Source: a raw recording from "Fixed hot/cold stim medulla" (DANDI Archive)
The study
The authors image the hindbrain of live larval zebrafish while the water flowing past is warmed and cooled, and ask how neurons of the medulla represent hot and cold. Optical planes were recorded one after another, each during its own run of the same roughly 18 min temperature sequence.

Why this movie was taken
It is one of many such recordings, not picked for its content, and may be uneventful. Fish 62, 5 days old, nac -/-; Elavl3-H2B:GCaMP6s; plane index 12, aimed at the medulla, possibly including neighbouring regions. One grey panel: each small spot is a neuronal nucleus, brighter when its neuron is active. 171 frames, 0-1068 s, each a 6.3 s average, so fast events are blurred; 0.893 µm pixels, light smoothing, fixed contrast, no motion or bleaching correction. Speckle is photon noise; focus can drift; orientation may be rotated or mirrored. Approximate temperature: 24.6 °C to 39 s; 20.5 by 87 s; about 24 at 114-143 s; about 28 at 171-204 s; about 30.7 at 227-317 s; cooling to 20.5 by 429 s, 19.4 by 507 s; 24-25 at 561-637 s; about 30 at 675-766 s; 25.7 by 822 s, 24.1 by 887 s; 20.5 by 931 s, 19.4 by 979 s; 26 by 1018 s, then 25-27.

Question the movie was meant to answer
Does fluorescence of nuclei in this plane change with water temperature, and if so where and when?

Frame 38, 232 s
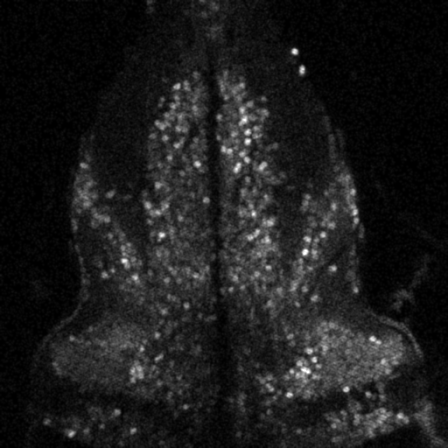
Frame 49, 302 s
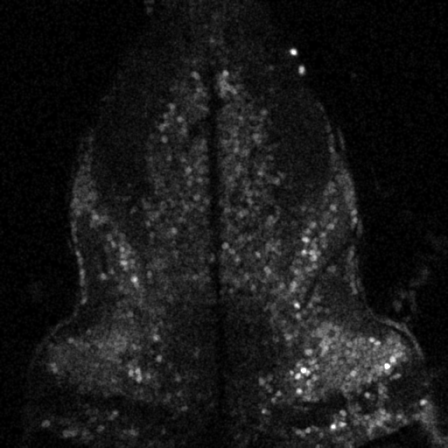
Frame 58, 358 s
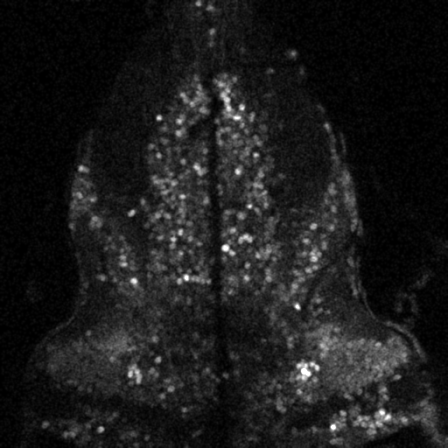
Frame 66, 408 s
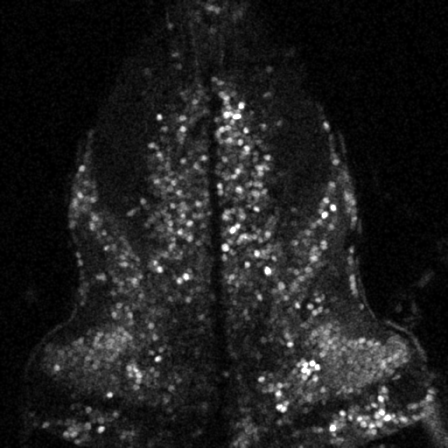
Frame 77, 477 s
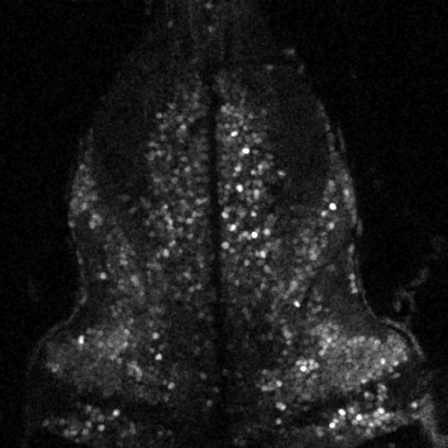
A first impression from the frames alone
A single weaker-column neuron lights up at the same place on both approaches to about 30 °C. Seen: at 214 s and again at 666 s one nucleus stands out strongly while almost the whole column is dim. It sits at the same position both times, about 450 s apart, and both times the water is heating from about 28 toward 30 °C. It is not conspicuous at 182 s or 635 s, although the layout (compact lateral group, spots outside the spinal end) is much the same, so a plane flip explains it less well than it explains the broad column rises. It is no longer prominent at 232 s or 697 s, but by then the view has changed. Inference: it may be a sparse heating or warm-threshold cell that fires before the population response. The earlier notes do not describe it.

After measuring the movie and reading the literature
One hindbrain nucleus flashes as water nears 28–30 °C
In one zebrafish larva, a single hindbrain nerve-cell nucleus stayed dim in all comparable cool frames but brightened about five- to six-fold at its peaks in both of the two warmings, while its neighbours did not, so it was probably active and not just drifting into focus; why it fired is untested.

A single nucleus near the midline of one larva's medulla brightens in both large warmings of this recording. That much is confirmed. What drives it is not: there are two warmings, no tail record, no in-plane cooling through the same temperatures, and no second run of the same cell.

The flash is not a focus accident. A dim nucleus sits at the same place in cool frames from the same plane, and the median of 31 static neighbours stays at 0.76–1.06 of normal while the cell reaches 5.2-fold at 214 s and about 6.2-fold at 666–672 s. Clipping makes those peaks lower bounds. The neighbours do dip in two bright frames, so focus is not perfectly constant, but a dip would dim the cell.

Activity starts earlier than the first reader saw. It begins at 176 s and 27.8 °C, recurs at 188 s on the nearly steady 28 °C plateau and again at 214 s, then at 660 s and 28.0 °C in the second warming. With one plane score and a two-fold cut, 0 of 34 frames below 27.7 °C are active against 9 of 10 at 27.7–29.6 °C. A three-fold cut keeps 5 of 10 and still 0 of 34. Shifting the traces in time gives p=0.022, the lowest that test allows, after allowing for 296 nuclei; independent shifts give 0.001.

The cell is not simply a heating-rate detector: none of 15 in-plane heating frames below 27.7 °C is active. It falls towards baseline at 29.9–30.0 °C, but only four near-plane frames show this (1.85, 2.1, 1.1, 1.5-fold). An adapting warm response, a preferred band, warmth-evoked swimming, and a sustained response lost to defocus all remain open. Out-of-plane rises of up to 1.8-fold in cold water cannot be assigned to this cell or excluded. That it precedes the population is unsupported, because the plane changes as the broad rise begins.

Could processing have made it? Averaging 15 frames, smoothing, gamma and fixed contrast affect all nuclei alike and cannot create a flash in one; averaging does hide brief swims and burst shape. A single optical plane cuts off the later time course.

Wider claims shrink under testing. A stricter count finds similar cells above chance in one of four testable other movies (fish 91: 7 cells, p=0.026), not in the three other planes of this fish (p=0.14–0.30).

No source paper was found. The nearest paper opened describes transient and sustained temperature-tuned neurons in mouse cortex (PMC9946826). What is left is one well-controlled example of a warm-linked hindbrain neuron, an expected kind of cell.

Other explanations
(1) Focus change bringing a bright nucleus into view: about 5%. Against: dim nucleus at the same spot in cool frames, neighbours near normal. For: local plane score falls from 0.80 to 0.69 by frame 109 and neighbours dip to 0.76 at two bright frames, though a dip would dim the cell, not brighten it.
(2) Coincidental spontaneous bursting: about 15%. For: chosen after looking, bursty trace, two warmings. Against: 0 of 34 cool frames and the shift tests.
(3) Swimming or arousal evoked by warmth: 25–30%, contained within the leading 80%. Not testable without tail data; coarse image motion is not raised at onset, but 6.3 s averages hide brief swims.
(4) Sustained warm response truncated by defocus: about 15–20%, also within the leading 80%. For: few in-plane frames at 30 °C. Against: neighbours at 0.95 and 1.05 in frames 109–110 while the cell is 2.1 and 1.1.
(5) Direct temperature effect on the indicator: negligible for one nucleus among steady neighbours.

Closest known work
Nearest paper opened: PMC9946826 (passages), mouse cortex neurons tuned to warm or cool with transient and sustained responses. Same: sparse single neurons activated by mild warming. Differs: cortex, mammal, and warm responses mainly sustained.
PMC10624821 (passages opened): Drosophila neurons with transient ON responses to heating and cooling, independent of absolute temperature; this cell ignores heating below 27.7 °C.
PMC8197303 (passages opened): transient heat-stress calcium signals in zebrafish, in integument.
Haesemeyer and colleagues' larval zebrafish heat-circuit study is a lead from memory only; the id I tried was not in the collection.
Left as new: only this individual example in larval medulla, with onset near 27.8 °C twice; not a new class.

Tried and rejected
Plane flip as cause: rejected. Mirror partner: 0 of 4 candidate nuclei active in both warmings. Uniqueness: not absolute; a second nucleus (x=256, y=273) is comparable in the peak test. Peak-based counts in this plane ranged from 3 (strict, in-plane only) through 9 to 12; by window mean only 2 of 296 nuclei or 3 of 512 (p=0.05) qualify, so a population claim is dropped. Cooling limb not testable. Cell not followed to planes 1, 2, 6. Fish 91: 24 of 27 peak-criterion cells are transient, but only 7 pass the stricter statistic.

